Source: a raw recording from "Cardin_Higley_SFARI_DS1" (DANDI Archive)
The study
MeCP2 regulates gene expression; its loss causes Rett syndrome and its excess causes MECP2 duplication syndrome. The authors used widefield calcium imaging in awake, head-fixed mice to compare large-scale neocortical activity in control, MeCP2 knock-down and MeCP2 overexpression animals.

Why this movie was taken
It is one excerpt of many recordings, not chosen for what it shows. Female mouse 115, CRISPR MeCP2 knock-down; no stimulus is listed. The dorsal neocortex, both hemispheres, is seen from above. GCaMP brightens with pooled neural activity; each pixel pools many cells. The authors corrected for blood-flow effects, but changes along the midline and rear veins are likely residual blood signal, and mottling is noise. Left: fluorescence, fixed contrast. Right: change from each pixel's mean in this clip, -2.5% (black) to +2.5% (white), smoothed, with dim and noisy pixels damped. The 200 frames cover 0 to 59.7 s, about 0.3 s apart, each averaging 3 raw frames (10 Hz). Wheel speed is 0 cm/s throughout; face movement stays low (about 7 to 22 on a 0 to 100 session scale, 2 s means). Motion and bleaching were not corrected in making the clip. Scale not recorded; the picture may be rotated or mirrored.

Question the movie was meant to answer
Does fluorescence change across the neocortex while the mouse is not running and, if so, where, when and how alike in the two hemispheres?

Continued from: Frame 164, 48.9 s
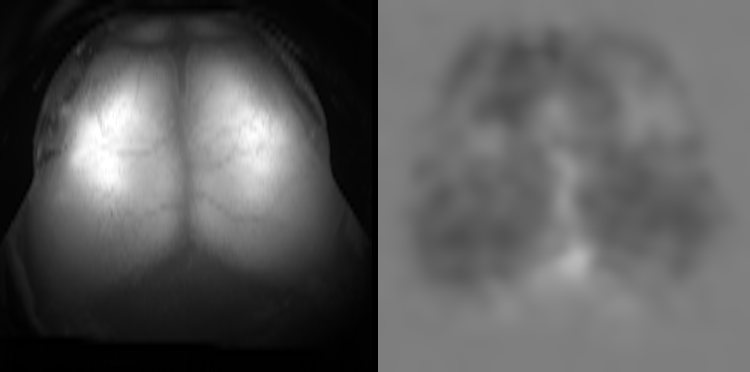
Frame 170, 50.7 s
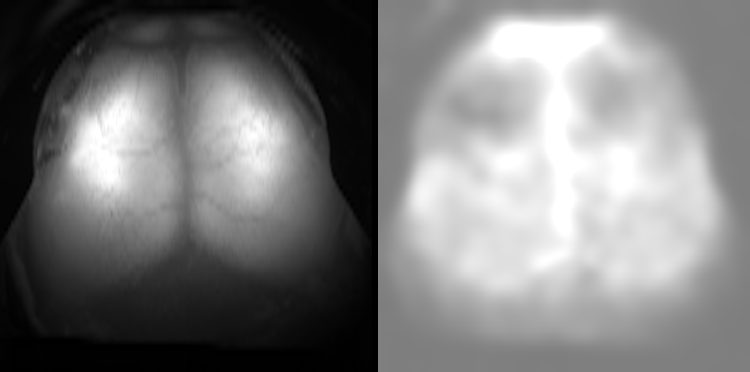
Parietal, lateral and visual cortex probably fire in another broad bilateral burst, this time mixed with a strong change in blood signal. After hovering near or slightly below average through 49.8 s, both hemispheres rise by nearly 1% behind the frontal areas at 50.1 s. The rear sinus junction is still dark then and the midline is little brighter than the cortex beside it, so draining sinus blood cannot easily explain that first rise.

By 50.7 s most of the posterior and lateral cortex is strongly raised, and paired central, probably medial somatosensory or parietal, patches exceed +2%. Anterolateral areas, probably motor and orofacial somatosensory, are raised about half as much in matching patches, unlike at 24.3 s, when their cores stayed near average. A uniform brightening is therefore unlikely, and shared thalamic or neuromodulatory drive could recruit mainly the rear. Without running, face movement is again higher in this 2 s period (21, after 14), as it was around the 11.4 s burst, so a brief rise in arousal or a facial movement could accompany it.

The bulb margin lightens from 49.5 s, the frontal midline by 50.4 s, and the whole sinus by 50.7 s, to +2.5%. Venous emptying probably inflates the final jump and hides retrosplenial activity.

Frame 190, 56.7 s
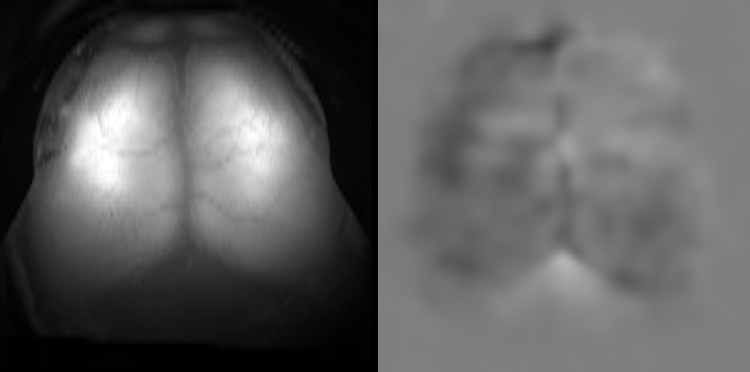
The burst spreads forward and becomes the clip's longest raised spell, so it is not a brief posterior event like those at 11.4 and 24.3 s. Parietal and lateral cortex stay at 1.7–2.0% through 51.6 s, while frontal and anterolateral areas climb to about +1.5%, making the rise nearly uniform. The midline is then no brighter than its neighbours by more than about 0.2%, though still strongly raised, and the rear junction loses its light signal only by 51.9 s. Posterior firing, a wider arousal-related activation and tissue blood losing absorption could all contribute; in awake mice, large shared haemodynamic swings follow pupil-linked arousal (PMC4922613).

Cortex falls to 0.6–1.1% by 52.8 s without returning to average, and rises again at 54.6–55.8 s, mainly in frontal and lateral areas. The bulb margin stays above +1.5% through 53.7 s and the outer rim is light with it. The rear junction is dark at 53.1–53.7 s, then light by 55.2 s; blood probably dominates these changes and adds to the later broad rise.

By 56.7 s both hemispheres have dropped, most in lateral, probably somatosensory, cortex of the brighter-resting one, while the opposite frontal cortex stays near average. The rear junction is slightly light, so sinus filling is an unlikely cause. Some quietening is probable.

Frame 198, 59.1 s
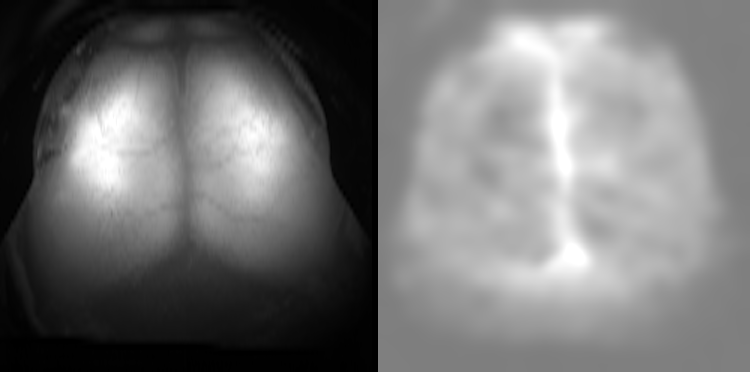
Both hemispheres swing from one of the clip's deeper broad dips to a widespread rise, a change probably driven largely by blood. The 56.7 s dip mostly clears by 57.0 s, weakening the case for sustained quietening. Anterolateral cortex of the brighter-resting hemisphere dips at 57.3 s, and both sides are mildly low at 57.6 s as the midline sinus lightens strongly.

Nearly all cortex then falls together, reaching its low at 58.2 s, deepest along the lateral and posterior rims. The midline is no darker than its neighbours, so sinus filling alone cannot explain this; as at 43.8 s, shared neuronal quietening, tissue blood or both could. Paired patches are less affected, perhaps through continued local firing, but they overlie bright resting fluorescence, where blood may alter the signal less.

Cortex nears average by 58.8 s, then rises by about 1% with the bulb margin and outer rim at 59.1 s, as the sinus passes +2%. With no parietal peak, this resembles 47.7 s, not another posterior burst.

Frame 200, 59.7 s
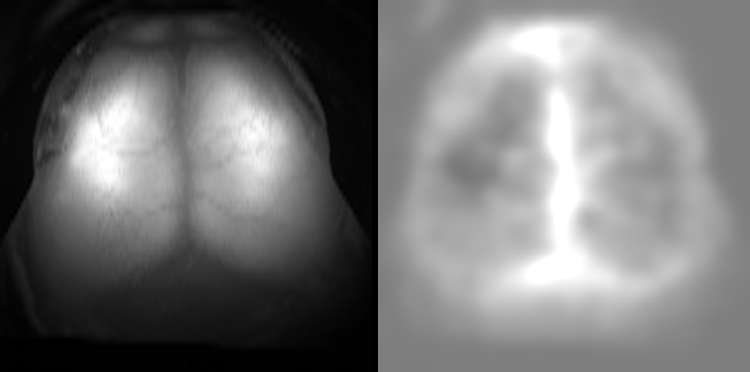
Absorbing blood probably drains from the large sinuses as the clip ends, while the cortex keeps most of the shared rise of 59.1 s. At 59.4 s and 59.7 s frontal, parietal and visual areas stay about 0.6–1.1% above average; only central and lateral areas slip back, to roughly 0.5–0.9%. By 59.7 s the midline and rear junction widen beyond +2.5%, with light side branches that look like draining veins. The bulb margin and outer rim are also light. The vessels show no measurable sideways shift.

A small central-lateral patch, probably somatosensory, returns to average in the brighter-resting hemisphere, with a weaker counterpart opposite that stays raised; modest local quietening is possible. Similar central areas were also spared in the 58.2 s dip, when the rim fell most. Swinging less in both directions suits a blood effect concentrated at the rim, weakening the case for continued local firing there.

Overall, this resting cortex changes without running: the posterior bursts at 11.4 and 24.3 s are the clearest bilateral neural events, with a smaller one at 4.2 s, and 50.7 s is less certain. Without matched controls, none can be attributed to MeCP2 loss.

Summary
Neurons across the dorsal cortex admit calcium as they fire, and GCaMP reports this as pooled, slightly slowed brightness. From other work, thalamic input, corticocortical and callosal axons and arousal-related neuromodulators coordinate such activity at rest. Here the cortex began with raised frontal and anterolateral signal (0.0 s), then changed mostly in brief events. Parietal, retrosplenial and visual areas fired strong bilateral bursts at 11.4 and 24.3 s, each falling to near average within about a second, and weaker ones at 4.2 and 9.9 s. Another rise at 50.7 s spread forward and kept the cortex about 1% above average until 56.4 s, mixed with blood signal. Anterolateral areas, probably motor and orofacial somatosensory cortex, rose at 13.2, 17.4, 19.2 and 37.8 s and dipped at 12.3–12.6, 25.2, 31.2, 35.1 and 46.8 s, sometimes against the rear. Between events the cortex neared its average (15.6 s). Broad dips at 43.8 and 58.2 s may combine neuronal quietening and tissue blood. The sinuses swung repeatedly, darkening strongly at 13.8, 18.3 and 29.1 s and lightening at 41.1, 46.2, 47.7 and 59.7 s, probably from changing blood content.

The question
Partly answered. Fluorescence clearly changes without running. The strongest evidence is the area-shaped posterior rises at 11.4 and 24.3 s, which remain after the midline and bulb-margin signals are regressed out, and the mirrored anterolateral rises at 19.2 and 37.8 s and dips at 25.2 s. The hemispheres change together within the 0.3 s sampling: matching areas correlate at 0.90–0.98, best in parietal cortex and least in lateral cortex, partly because they share blood signal. Amplitudes can differ: the 33.0 s rise favoured the brighter-resting hemisphere, the 20.4 s rise the dimmer. Average cortical signal also follows the midline sinus (correlation 0.81, no lag), so sinus, rim and uniform changes, as at 47.7 and 59.7 s, cannot be read as neural, and the 50.7 s rise and the broad dips stay uncertain. A resting control mouse shows similar parietal mirroring (0.97) and the same midline-dominated fluctuation, so neither is specific to knock-down. Areas were inferred, and one clip cannot show an MeCP2 effect.

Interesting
First, anterolateral cores stayed near average in the 24.3 s burst and sometimes moved against the rear. This could mean separately driven front and rear areas, but they are not opponents: over the clip they rise and fall together (correlation 0.71). I am moderately confident of the separate episodes, not the cause. Atlas-registered correlations over whole sessions, then thalamic or callosal silencing, would test it.

Second, the 11.4 and 50.7 s rises fall in the two 2 s periods with the most face movement (22 and 21), and 24.3 s in one of the next highest (18). In other mice, whisker twitches at rest raise cholinergic and noradrenergic axon activity (PMC10238096). My confidence is low: the record is coarse, 28–32 s reached 18 without a burst, and the 4.2 s rise came at 13. Frame-by-frame whisker and pupil traces would decide it.

Third, the sinuses often reversed within about a second, faster than the 1.2 s lag of blood volume behind firing in awake mice would suggest (PMC7758068). The vessels do not shift measurably sideways, so breathing or bracing that changes venous pressure is likelier than lateral brain movement; movement in depth is not excluded. Both hemispheres also dimmed at 43.8 and 58.2 s without a darker midline, possibly low-arousal pauses or tissue blood. Respiration and pupil recordings, raw reflectance and a calcium-insensitive fluorophore would separate these.

